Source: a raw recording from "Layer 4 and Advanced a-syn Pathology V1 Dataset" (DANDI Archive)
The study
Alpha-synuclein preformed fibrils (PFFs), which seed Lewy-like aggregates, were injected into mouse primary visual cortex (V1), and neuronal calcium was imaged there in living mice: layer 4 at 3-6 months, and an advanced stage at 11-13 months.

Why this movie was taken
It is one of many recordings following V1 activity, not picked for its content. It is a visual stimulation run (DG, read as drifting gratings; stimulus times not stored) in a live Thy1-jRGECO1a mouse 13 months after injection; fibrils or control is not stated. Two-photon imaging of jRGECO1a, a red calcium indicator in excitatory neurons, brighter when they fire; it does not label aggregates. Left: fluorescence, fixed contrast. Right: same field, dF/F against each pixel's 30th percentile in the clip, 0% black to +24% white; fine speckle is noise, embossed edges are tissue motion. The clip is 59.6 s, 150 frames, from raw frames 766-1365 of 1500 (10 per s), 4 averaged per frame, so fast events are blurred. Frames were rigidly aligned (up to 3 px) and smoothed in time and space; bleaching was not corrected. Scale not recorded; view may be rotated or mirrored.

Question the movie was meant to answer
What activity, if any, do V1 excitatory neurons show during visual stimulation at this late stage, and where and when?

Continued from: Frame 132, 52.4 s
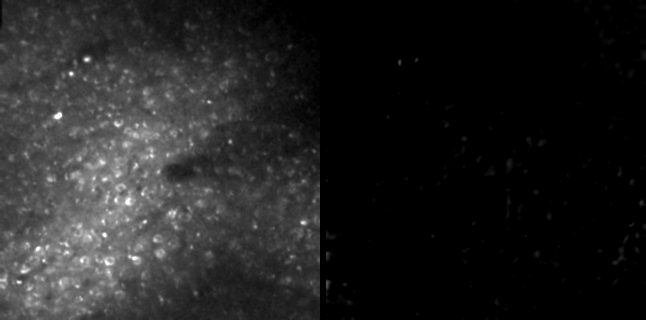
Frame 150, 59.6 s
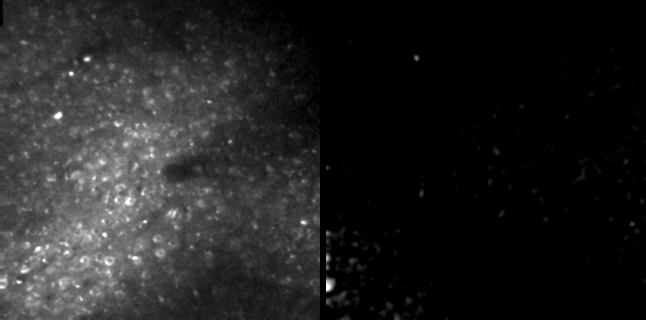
V1 ends the clip with shared activity still rising and falling, probably as common input to dendrites and axons keeps returning. Against the slow dimming, neuropil calcium crests at 53.2 s, strongest around the compact bodies, reaches a trough at 54.4-55.2 s, crests again near 56.8 s, sinks to 58.4-58.8 s and is rising at 59.6 s. Each swing is about 4-5%, within the range of the early waves, and the troughs and crests come nearly four seconds apart. In dF/F most tissue is below baseline because bleaching or focus drift has lowered its brightness, so darkness alone does not mean silence. The last recovery is strongest in the band's corner, where image offset at the field's edge may exaggerate it.

No neuron shows a convincing burst here. A small spot in the band brightens about 9% at 56.4 s and is gone by 57.2 s, so its firing is tentative. The persistent spot from 57.2 s lies on a compact body, and the brightest corner signals hug the field's edge, so displacement is the safer reading.

Overall, excitatory neurons in this V1 still show sparse, sometimes repeated transients and probable shared waves 13 months after injection. Without stimulus times, treatment identity or a control, neither visual drive nor an alpha-synuclein effect can be established.

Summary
Excitatory neurons in V1 let in calcium when they spike. jRGECO1a reports this in ring-shaped somata and in the neuropil of dendrites and axons between them. Two modes of activity appear. Neuropil calcium rises across much of the field, probably from common input, then falls, usually within about one to three seconds. The clearest crests come near 0.4-1.6, 4.0, 9.2, 12.8, 16.0-17.2, 20.8, 25.2, 29.2, 36.0, 44.0, 50.8, 53.2 and 56.8 s, and the deepest troughs near 2.8, 14.8, 18.4, 22.0 and 30.8 s. Sparse somata or processes also brighten briefly, and some do so repeatedly. One ring-shaped soma fires clearly at 0.0-0.8, 3.6-4.0, 19.6, 31.6-32.0 and 50.8 s. A spot across the band rises at 4.4, 9.2, 20.8 and 25.6 s. The largest transient, far beyond the compact bodies, runs from 43.6 to 45.6 s. The whole field dims by about 15% over the clip, from bleaching or focus drift. That makes late dF/F look almost silent, but against the trend the late waves are only modestly smaller, still 4-5% from trough to crest.

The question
Partly answered. Some V1 excitatory neurons probably still fire at this late stage, singly, repeatedly and in at least one near-synchronous group. The best evidence is localised, reversible signals without dark partners: the recurrent ring-shaped soma, the group of four or more cells at 32.0 s, the spot at 29.2 s and the transient at 43.6-45.6 s. These are scattered through the densely labelled band and beyond the compact bodies. Broad neuropil waves continue throughout and are probably neural, but they are only a few per cent, and movement or focus change may inflate them, most clearly near 44 s. A four-second rhythm suggests repeated drive, yet the frames cannot prove visual drive, tuning or any alpha-synuclein effect, because stimulus times, treatment identity and a control are missing.

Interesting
1. Neuropil calcium carries a rhythm of about 4.0 s that keeps the same timing in the first, middle and last third of the clip, though its strength roughly halves and it is hidden near 38-41 s. A 4 s rhythm also appears in another mouse's recording and in this mouse at 11 months, but is weak or absent in two other recordings. A fixed grating cycle is therefore likelier than a spontaneous rhythm; confidence is moderate. In healthy V1, neuropil follows gratings more reliably than single cells do (PMC5519560). Test by aligning traces to stimulus, running and pupil records, with a calcium-insensitive fluorophore to measure focus artefacts.

2. A few cells account for several transients and skip many waves. Four of the ring-shaped soma's five clear bursts fall near multiples of four seconds, while other cells fire out of step, such as the one still bright as neuropil collapses at 44.4-44.8 s. Tuning to particular gratings or local input could explain this; confidence is moderate. In somatosensory cortex, fibril seeding raised spontaneous activity and synchrony (PMC8643497), so grouped firing as at 32.0 s deserves comparison with controls. Test with motion-corrected, neuropil-subtracted traces over the whole run and repeated gratings.

3. A few compact bodies stay very bright throughout, and their dF/F changes mostly track displacement. Lysosomal deposits are a good candidate, since jRGECO1a is known to accumulate there in V1 neurons and in Thy1-jRGECO1a lines (PMC4846379, PMC6181368); unhealthy, indicator-filled cells remain possible. I am fairly confident they are not simply firing, but unsure what they are. Test with z-stacks, then histology for lysosomes and phosphorylated alpha-synuclein, against control mice.

